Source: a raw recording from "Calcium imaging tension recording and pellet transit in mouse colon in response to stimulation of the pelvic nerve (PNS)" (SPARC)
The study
The authors examine how PNS affects colonic motility. The whole colon is excised from adult mice, flushed, pinned in a dish and perfused with oxygenated Krebs-Ringer solution at 35 degrees. Separate recordings image cholinergic neurons, nitrergic neurons or interstitial cells of Cajal (ICC).

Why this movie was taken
It is one of many recordings collected to capture calcium and movement responses of the middle colon; it was not chosen for what it shows and may be uneventful. GCaMP6f is expressed in cholinergic (ChAT) myenteric neurons; grey is GCaMP, brighter when calcium rises. Single widefield panel, gamma 0.8, one contrast throughout. The stimulus is labelled 20 Hz, 10 s; its onset is not clearly given. There are 479 frames, each the mean of 5, so brief signals are blurred. Reading 0.5 in the file name as seconds per raw frame gives about 0 to 1195 s, but sister files say 0.05, so the time base is doubtful. Scale is uncertain ('20x', '1.117' in the name). Movement, focus changes and bleaching are uncorrected, so brightness changes need not be calcium.

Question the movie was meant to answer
Do calcium signals in cholinergic myenteric neurons, or the position of the tissue, change during a recording with PNS, and if so where and when?

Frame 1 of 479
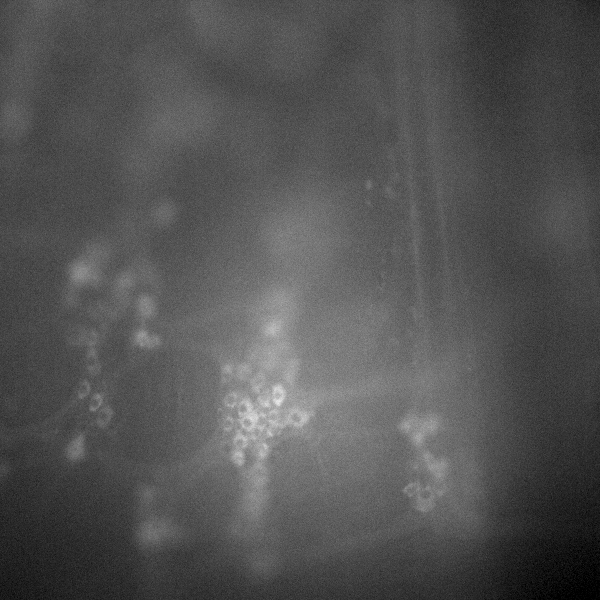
The myenteric plexus, a sheet of ganglia between the longitudinal and circular muscle layers of the colon, drives the motor patterns of the gut wall. Its cholinergic neurons include excitatory motor neurons, which contract muscle through acetylcholine, and interneurons that relay signals along the gut; some sensory neurons are cholinergic too. In other work, pelvic parasympathetic axons reach colonic ganglia and excite enteric neurons largely through nicotinic receptors. A 20 Hz, 10 s train therefore tests whether that input recruits these cells, and whether their output moves the wall.

Here GCaMP6f marks one densely packed central ganglion, with smaller neuron clusters on either side. Many somata appear as rings because the sensor fills the cytoplasm but is largely excluded from the nucleus, so a ring alone does not indicate firing. Faint bands leaving the central ganglion are probably internodal strands carrying axons to its neighbours. Other clusters are blurred, suggesting that the wall is not flat and only part of the plexus lies in focus.

A few somata are brighter than their neighbours, but that could reflect expression or depth as easily as calcium. This frame sets the starting brightness and position; it cannot show whether the network is quiet or already active.

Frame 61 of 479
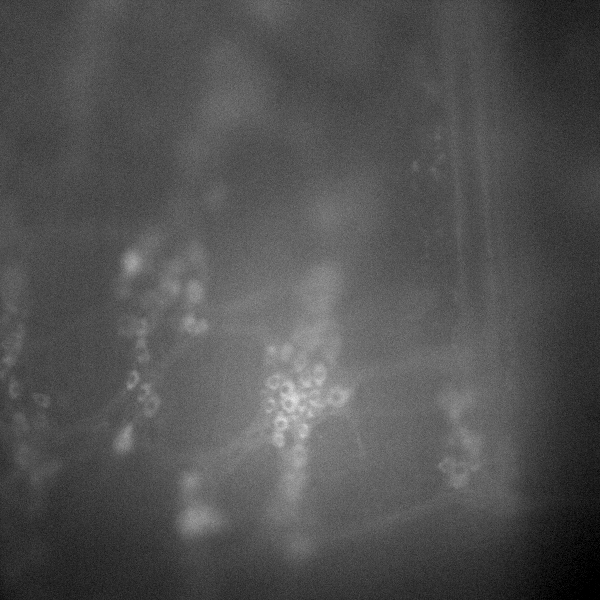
The plexus is already active between contractions, one or a few cholinergic neurons at a time, while the gut wall slides slowly beneath it. There is no ganglion-wide GCaMP6f rise, but single somata flash: one at the upper end of the central ganglion within the first frames, several blurred cells in the upper part of one flanking ganglion soon after, then the same lower soma of the central ganglion twice. These flashes last a few frames, and close neighbours stay at their resting brightness, so focus cannot explain them. Near the end, an elongated neuron at the central ganglion's outer edge lights up with its process, together with cells in both flanking groups, which suggests a brief shared input. In other mouse colons about 60% of cholinergic neurons are active between large contractions, many of them sporadically (PMC11937701).

The central ganglion and its flanking clusters are carried the same way in steps, bringing another ganglion into view, and partly return at the end, about when the shared flash occurs. The outer clusters end about 5% closer together, which hints at local shortening, though tilt could contribute. Mouse colonic ganglia usually lie elongated around the circumference, so this is probably mainly movement along the gut. Without the stimulus onset, neither movement nor flashes can be assigned to PNS.

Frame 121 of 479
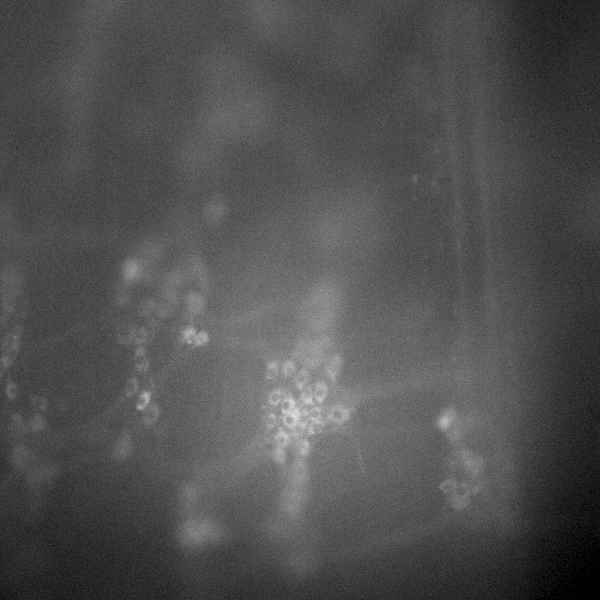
Cholinergic neurons become busier, probably through synaptic recruitment. An elongated soma at the outer edge of the central ganglion, which flashes early, fires again and again. A gap-facing soma of that ganglion and the upper soma of one flanking cluster then rise together within two frames, and cells in the other flanking ganglion follow. Most surrounding rings barely change, which focus alone cannot easily explain. As the first central cells fade, the gap-facing one flares again, and in the neighbouring ganglion activity passes from one ring-shaped soma to the one beside it, which still glows now. Most others have settled.

The wall's sideways excursion, probably along the gut, begins with this activity, peaks around when the brightest cells do, then largely reverses. Excitatory motor output could drive it, but stretch could equally excite mechanosensitive neurons. A crosswise displacement remains, uneven between ganglia, so the wall is deforming or rotating.

Repeated flashes of a few cells, without one common onset, look more like stronger ongoing activity or a small spontaneous motor event than the start of a nerve train. Isolated flashes fall by half in about three frames. That suits GCaMP6f if each raw frame lasts 0.05 s, making it 0.75 s, but is implausibly slow at 0.5 s.

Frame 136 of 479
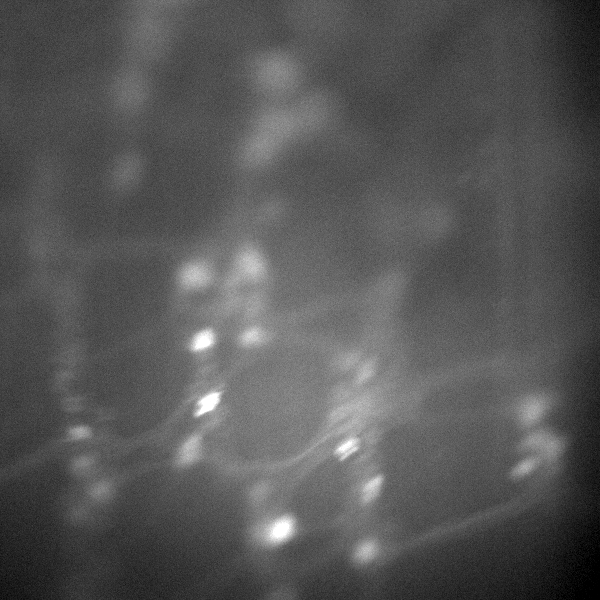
A much wider set of cholinergic neurons is now recruited, and the wall then lurches. The burst begins abruptly: several somata of the far flanking cluster go from resting to intense within one frame, defocused clusters join within the next frame or two, then one soma at the edge of the central ganglion and cells in the opposite flanking ganglion. Most central rings stay dim, so recruitment is selective. The internodal strands also stand out more, possibly from calcium in firing axons.

The wall only creeps for eight or nine frames while these cells light up. The large sideways jump comes after that, fast enough to smear somata within one averaged frame. Activity leading movement favours excitatory motor output over stretch as the trigger, although contraction outside the field could contribute. The far cluster travels farther than the others, suggesting local lengthening as shortening muscle elsewhere pulls, though tilt is possible.

Near-synchronous onset across separate ganglia suggests a shared input, and makes this the strongest PNS candidate so far. On the 0.05 s time base it starts just under 31 s into the recording and leads the jump by about 2 s. In published mouse colon recordings, 20 Hz PNS excites a subset of cholinergic neurons within 1 s, before the wall moves (PMC11937701). A spontaneous motor complex remains possible.

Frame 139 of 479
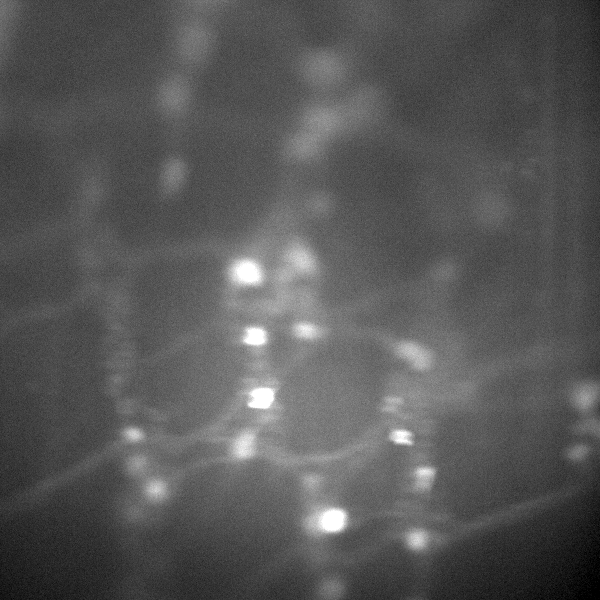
The wall is now being hauled along nearly as a single sheet while the recruited cholinergic neurons stay active. All the ganglia keep moving the same way at a fairly steady pace, probably along the gut. Spacing between the outermost clusters is almost unchanged, so this stretch seems to be carried by muscle contracting elsewhere rather than shortening itself; the local lengthening suggested earlier does not continue. Travel turns from oblique to almost purely sideways, with slight rotation, perhaps as the balance of muscle pull changes.

Recruitment is still growing, cell by cell. One defocused soma above the two intense neurons brightens strongly over the last two frames, while its neighbour at similar blur does not, favouring a calcium rise over focus. The strongest cells stay bright, consistent with continued firing or slow calcium clearance. Weaker brightening in the trailing cluster could reflect more even illumination as it leaves the field edge.

Ongoing activity with sustained movement fits excitatory drive, but stretch may now be recruiting the late cell. PNS remains unproven.

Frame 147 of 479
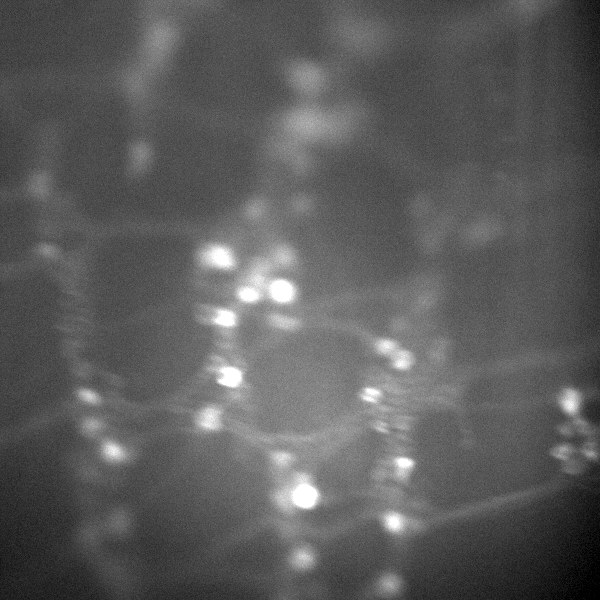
The wall stops, then turns back: the pull on this segment has changed sides. The ganglia slow and reverse partway through the interval, then move faster on the return, and the small flanking cluster slips partly out of view at the turn. The cluster that trailed outward now leads, and the plexus lengthens about 7% between the outermost groups, so the local lengthening that had paused resumes. In other mouse colons, a large contraction often opens with a small shift tied to longitudinal muscle calcium, followed by a larger movement the other way as the circular muscle contracts (PMC11937701). This turn fits that order, although no muscle signal is recorded here, and pull from elsewhere or tilt could contribute. Brief sharpening around the turn shows that the wall also shifts in depth.

Cholinergic firing is not simply switching off as the wall turns. In the looser ganglion across the central gap, a previously dim neuron begins to glow before the turn and rises steeply during the return, as the soma below it fades, which favours calcium over focus. In the densely packed ganglion, one soma dims while the one above brightens. The strongest cells of the looser ganglion stay bright. Such handover fits continuing synaptic recruitment, but stretch could excite the late neuron; neither implicates PNS specifically.

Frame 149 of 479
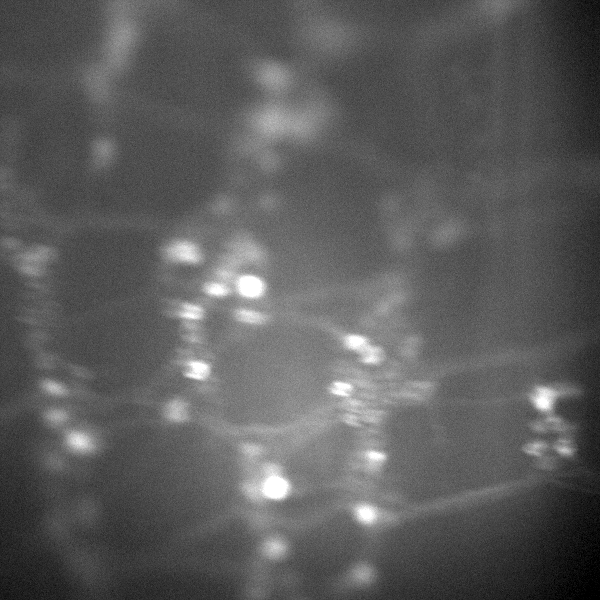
The gut wall is still being drawn toward the side that now leads. It moves at a steady pace, with no second lurch, so the pull seems sustained. The leading ganglia travel farther than the trailing ones, adding nearly 2% to the plexus's length, while its span across that direction narrows by a similar amount. Passive stretching of the wall could do this, as could circular muscle contraction within it; slight rotation or tilt may contribute.

Cholinergic neurons are still being recruited individually. In the leading outer cluster, a dim neuron lights up within one frame while the soma beside it does not, favouring a calcium rise over focus. Several rings in the ganglion across the central gap also brighten modestly, whereas a soma at the lower end of the opposite row fades. The two most intense neurons remain bright. Because these changes occur during lengthening, stretch may be recruiting some cells, though continued synaptic drive fits equally well. Neither establishes PNS as the source.

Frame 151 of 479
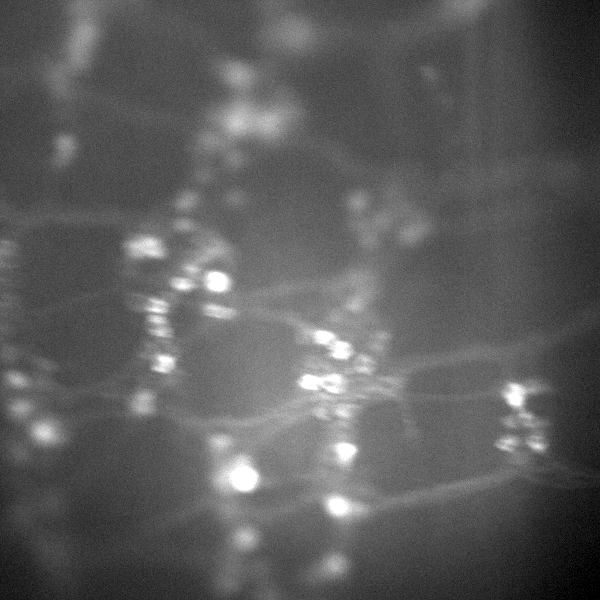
Cholinergic recruitment is strengthening within the densely packed ganglion on the trailing side of the central gap. There, a soma touching one of the already bright cells at the ganglion's inner edge lights up only in the last frame, while a cell lower in the same row brightens over both steps. Several neighbouring rings and a fine strand also sharpen, so focus explains some of the change, but the first cell rises far more than they do, favouring calcium. Its late start beside a neighbour that was already active could reflect local synaptic relay, although both may receive common input with different delays. The two most intense neurons stay bright.

The wall keeps moving toward the leading side at nearly the same pace. It lengthens by nearly another 2% and narrows crosswise by about as much, continuing the sustained pull. Because this deformation is gradual while the new cell's rise is abrupt, stretch would have to act through a threshold to explain it; synaptic drive is probably simpler. PNS remains unproven.

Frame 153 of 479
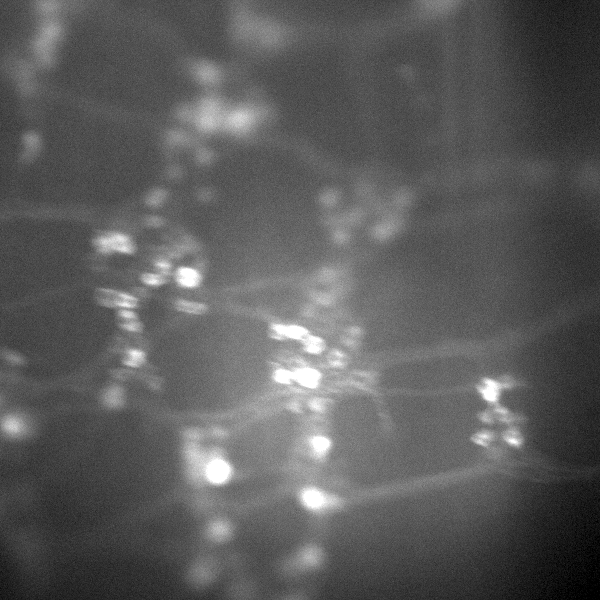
Recruitment in the densely packed ganglion is still spreading from cell to cell. In its upper bright pair, a dim soma on the inner edge lights up within one frame and stays bright. In the lower pair, the outer cell goes from a ring to almost uniformly bright in the same step. Strands and other rings nearby sharpen far less, so calcium is more likely than focus. One cell joins on the inner side and the other on the outer, which fits shared or branching synaptic input better than a wave crossing the ganglion.

Across the gap, a pair of elongated rings brightens more gradually, so depth could contribute. A soma above the lower intense neuron fades as cells around it become visible, leaving handover or focus possible.

The wall moves on but has begun to slow, by about a tenth, lengthening by nearly 2% and narrowing a little over 1%. Abrupt recruitment while the stretch eases still favours synaptic drive, though threshold mechanosensitivity remains possible; neither points specifically to PNS.

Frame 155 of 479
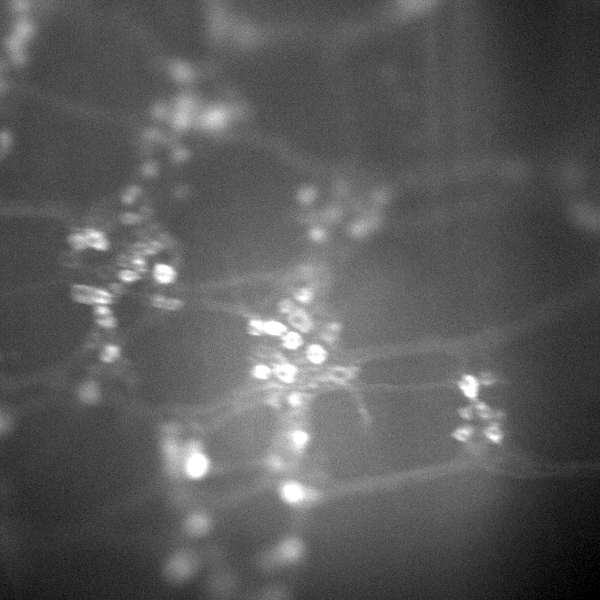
The densely packed ganglion is swinging through the focal plane as the wall is pulled, so recruitment is now harder to separate from depth. On its upper side a large oval ring, which was barely visible, and a few smaller neighbours become crisp mainly in the last frame. Several cells sharpening together mostly indicates tilt or a rise of the wall. The lower pair's outer cell resolves back into a ring, so its nearly uniform brightness in the previous note may have owed more to focus than I suggested, though falling calcium is also possible.

Some neurons still look newly active. A soma on the outer side of this ganglion brightens over both steps while its upper neighbour stays dim, and one soma in the defocused cluster above brightens without the cells beside it. Both fit selective synaptic drive, or stretch.

The wall continues the same way but slows further, by about a sixth, with lengthening and narrowing each down to roughly 1%. The traction is therefore easing while new cells still join. The source of drive remains unresolved.

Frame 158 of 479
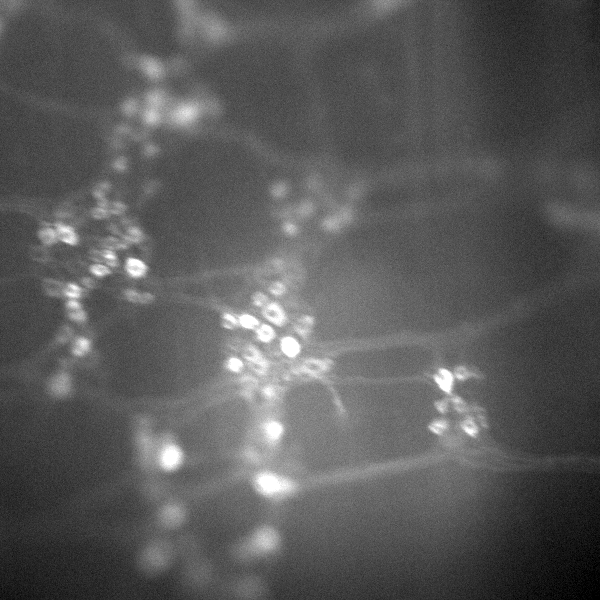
Activity in the densely packed ganglion keeps changing hands among cholinergic neurons. The soma on its outer side, already brightening in the last note, goes from a ring to an almost filled disc within one frame and stays bright. Focus alone should make a ring crisper, as it does for the large oval cell nearby, so GCaMP6f here probably reports rising calcium. Meanwhile the lower pair's outer cell keeps fading while its partner stays bright and a ring beside it sharpens; this makes falling calcium more likely than the previous note allowed. Such opposite changes fit staggered synaptic drive, with each cell firing and then recovering on its own schedule.

Rings in the leading cluster also separate more clearly, mostly because the wall is still tilting or rising through focus.

The wall keeps decelerating, and is now about a fifth slower than in the last interval. It lengthens by a little over 1% and narrows crosswise by about as much, consistent with a pull that is fading, local circular contraction or tilt. PNS remains unproven.

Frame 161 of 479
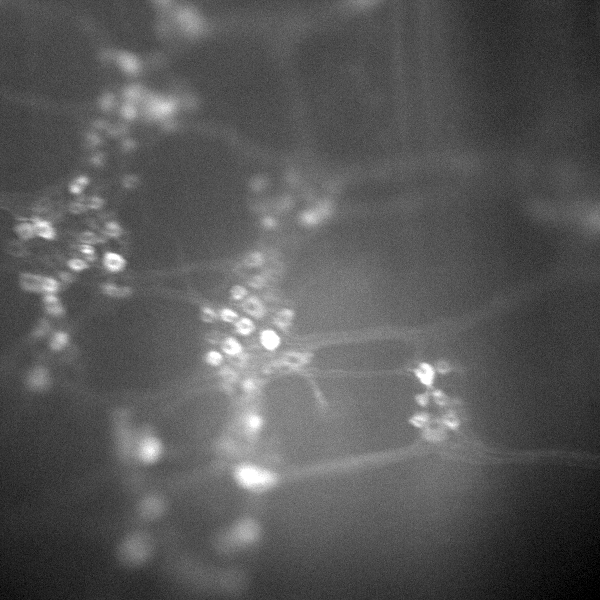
Some cholinergic neurons are now coming down while others are still rising, so the burst is past its peak in part of the plexus rather than ending everywhere at once. In the densely packed ganglion, the inner cell of the upper pair goes from a filled disc back to a ring, and a defocused soma between the ganglia dims at much the same blur, probably as calcium clears and firing slows. Beside the lower bright soma, a faint ring brightens step by step over the three frames as that soma fades, and in the leading ganglion a soma at the upper edge lights up. The outer-side neuron stays intense. This staggered turnover fits synaptic drive reaching cells at different times.

Focus still matters: the large oval cell and its upper neighbours soften together, so their fading is probably depth.

The wall goes on toward the leading side, slower again by about a fifth, with about 1% more lengthening and less narrowing. Movement and the brightest firing are thus declining together, but traction still outlasts some neurons' calcium signals, which could reflect muscle's slower response or drive from elsewhere. PNS remains unproven.

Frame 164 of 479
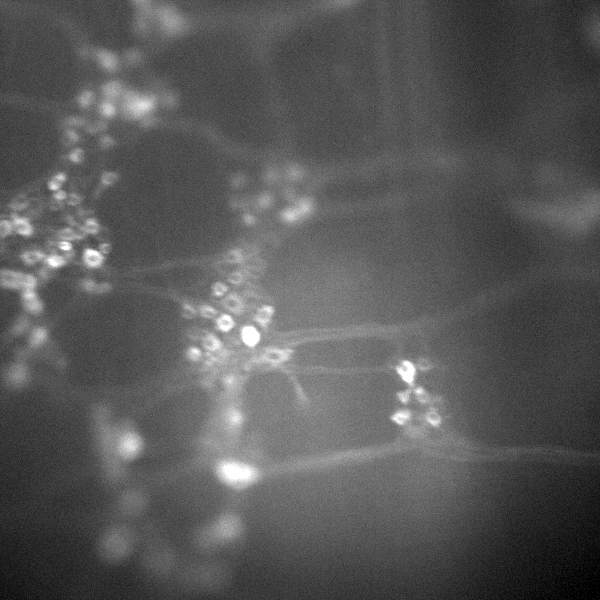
The plexus is in a mixed phase, with some cholinergic neurons recovering while others are newly recruited. In the densely packed ganglion, the inner cell of the upper pair dims further and both cells of the lower pair now fade, yet the upper pair's other cell and the intense outer-side neuron stay bright. Because neighbours diverge, falling calcium is likelier than defocus for the faders.

In the leading ganglion, a soma beside the lower bright cells goes from barely visible to a clear ring within one frame and stays lit. A small cell touching the bright inner-edge soma emerges in the same step. Simultaneous onset suggests shared synaptic input, although fine processes sharpening nearby show that focus contributes, especially for the small cell.

The wall still moves toward the leading side, but slows slightly after the first step. Lengthening is below 1% and narrowing is negligible, so stretch has nearly plateaued; this weakens ongoing stretch as the trigger for the new cells. PNS remains unproven.

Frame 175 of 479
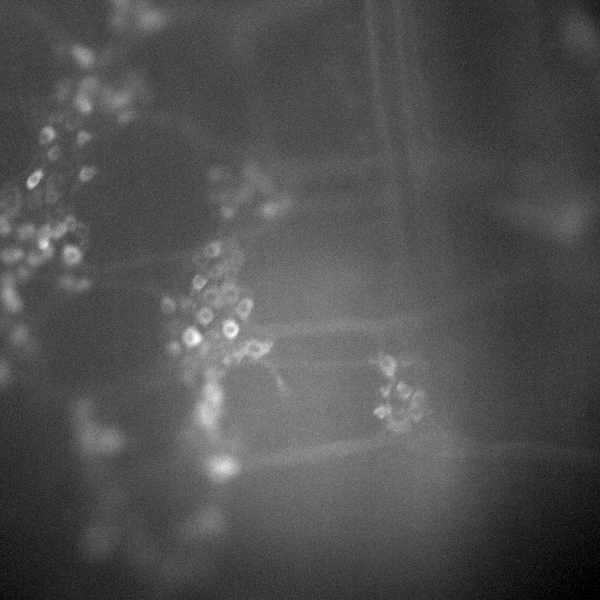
The burst is winding down across much of the plexus as the wall comes to rest. In the small flanking cluster on the trailing side, GCaMP6f falls step by step in the brightest somata while their rings stay resolvable, so declining calcium is likelier than defocus. In the densely packed ganglion, the outer-side neuron goes from a filled disc to a bright ring, consistent with slower firing.

Some cholinergic neurons still go against this trend. A lower soma on the gap-facing side brightens from a modest ring to one of the ganglion's strongest cells as a nearby bright ring fades, and a defocused soma below also gains. Both rises continue after movement has nearly stopped, favouring synaptic drive over ongoing stretch, although held tension could still act. A brief brightening around the large oval cell may be depth, since the wall also shifts through focus.

The wall coasts to a stop about halfway through, then holds with no further lengthening worth measuring and almost no recoil. Muscle tone elsewhere may be outlasting much of the neural activity. PNS remains unproven.

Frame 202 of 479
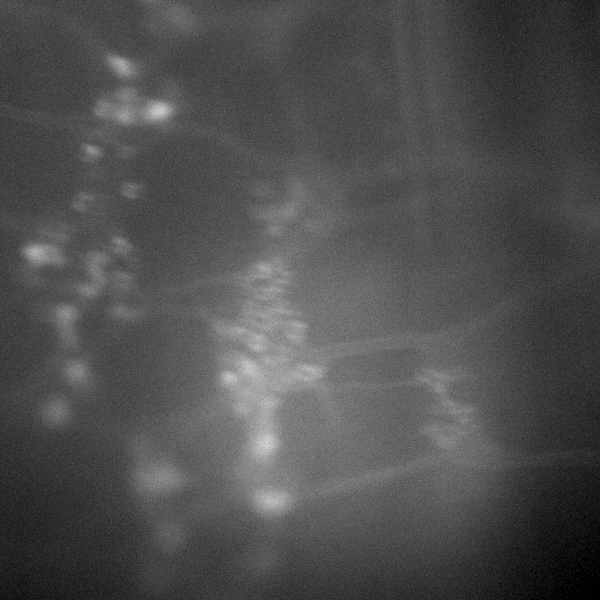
The plexus quietens, then a new bout of activity arrives as the wall swings back. The two intense neurons in the densely packed ganglion fade at different times: the outer-side one early, the gap-facing one later. Many neighbours also dim, probably from slower firing and calcium clearance, although changing depth contributes.

During this decline the wall makes a brief crosswise excursion, creeps on toward the leading side, and widens crosswise by about 5%. This undoes some of the earlier narrowing and fits circular muscle relaxing as cholinergic drive falls; tilt is an alternative.

The wall then returns rapidly, enough to smear somata into streaks. A large soma on the densely packed ganglion's outer edge flares despite the smear, then fades. A defocused soma in the upper leading ganglion brightens and stays bright, which favours calcium. Renewed synaptic drive or rapid stretch could recruit them; their onset cannot be separated from the movement. The earlier hold was a pause, not the end, and PNS remains unproven.

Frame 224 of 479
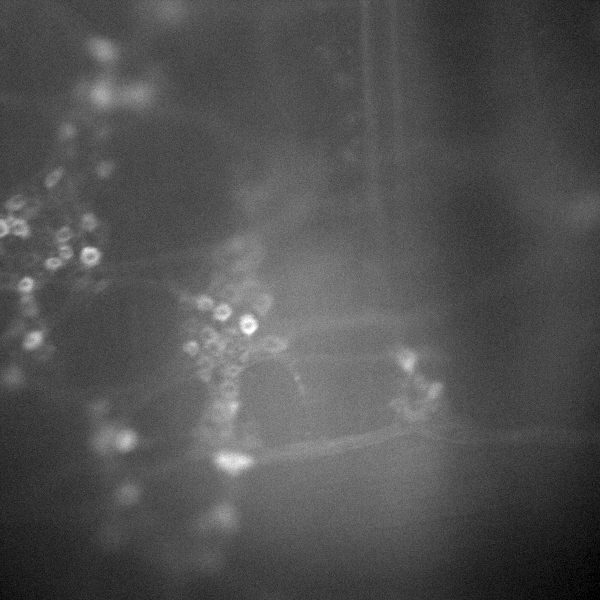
A second wave of cholinergic activity arrives as a series of volleys shared across the plexus. As the rapid return ends, somata in the densely packed ganglion, the looser ganglion and the small flanking cluster brighten together; they fade, then step up again, partly at first, most strongly and widely in the third volley, and once more near the end. The steps come about seven frames apart, and in the strongest one separated cells rise within one or two frames and fade over the next five. Members include a large ring at the looser ganglion's gap-facing edge, which stays bright while the soma above it fades, somata along the dense ganglion's upper gap-facing edge, and an elongated neuron at its lower end, which stays bright between volleys. In each ganglion most neighbours stay modest. Such timing fits a common synaptic drive better than relay from cell to cell.

The wall creeps in its return direction, then turns and moves steadily toward the looser ganglion, lengthening by roughly 3% and narrowing crosswise by about 5%. The first volley coincides with settling focus, but the later ones fall in smooth movement, so fast stretch explains them poorly. The volleys span the turn, so excitatory drive may help power the new pull, including circular shortening. Whether this drive is a late effect of PNS or spontaneous is not shown.

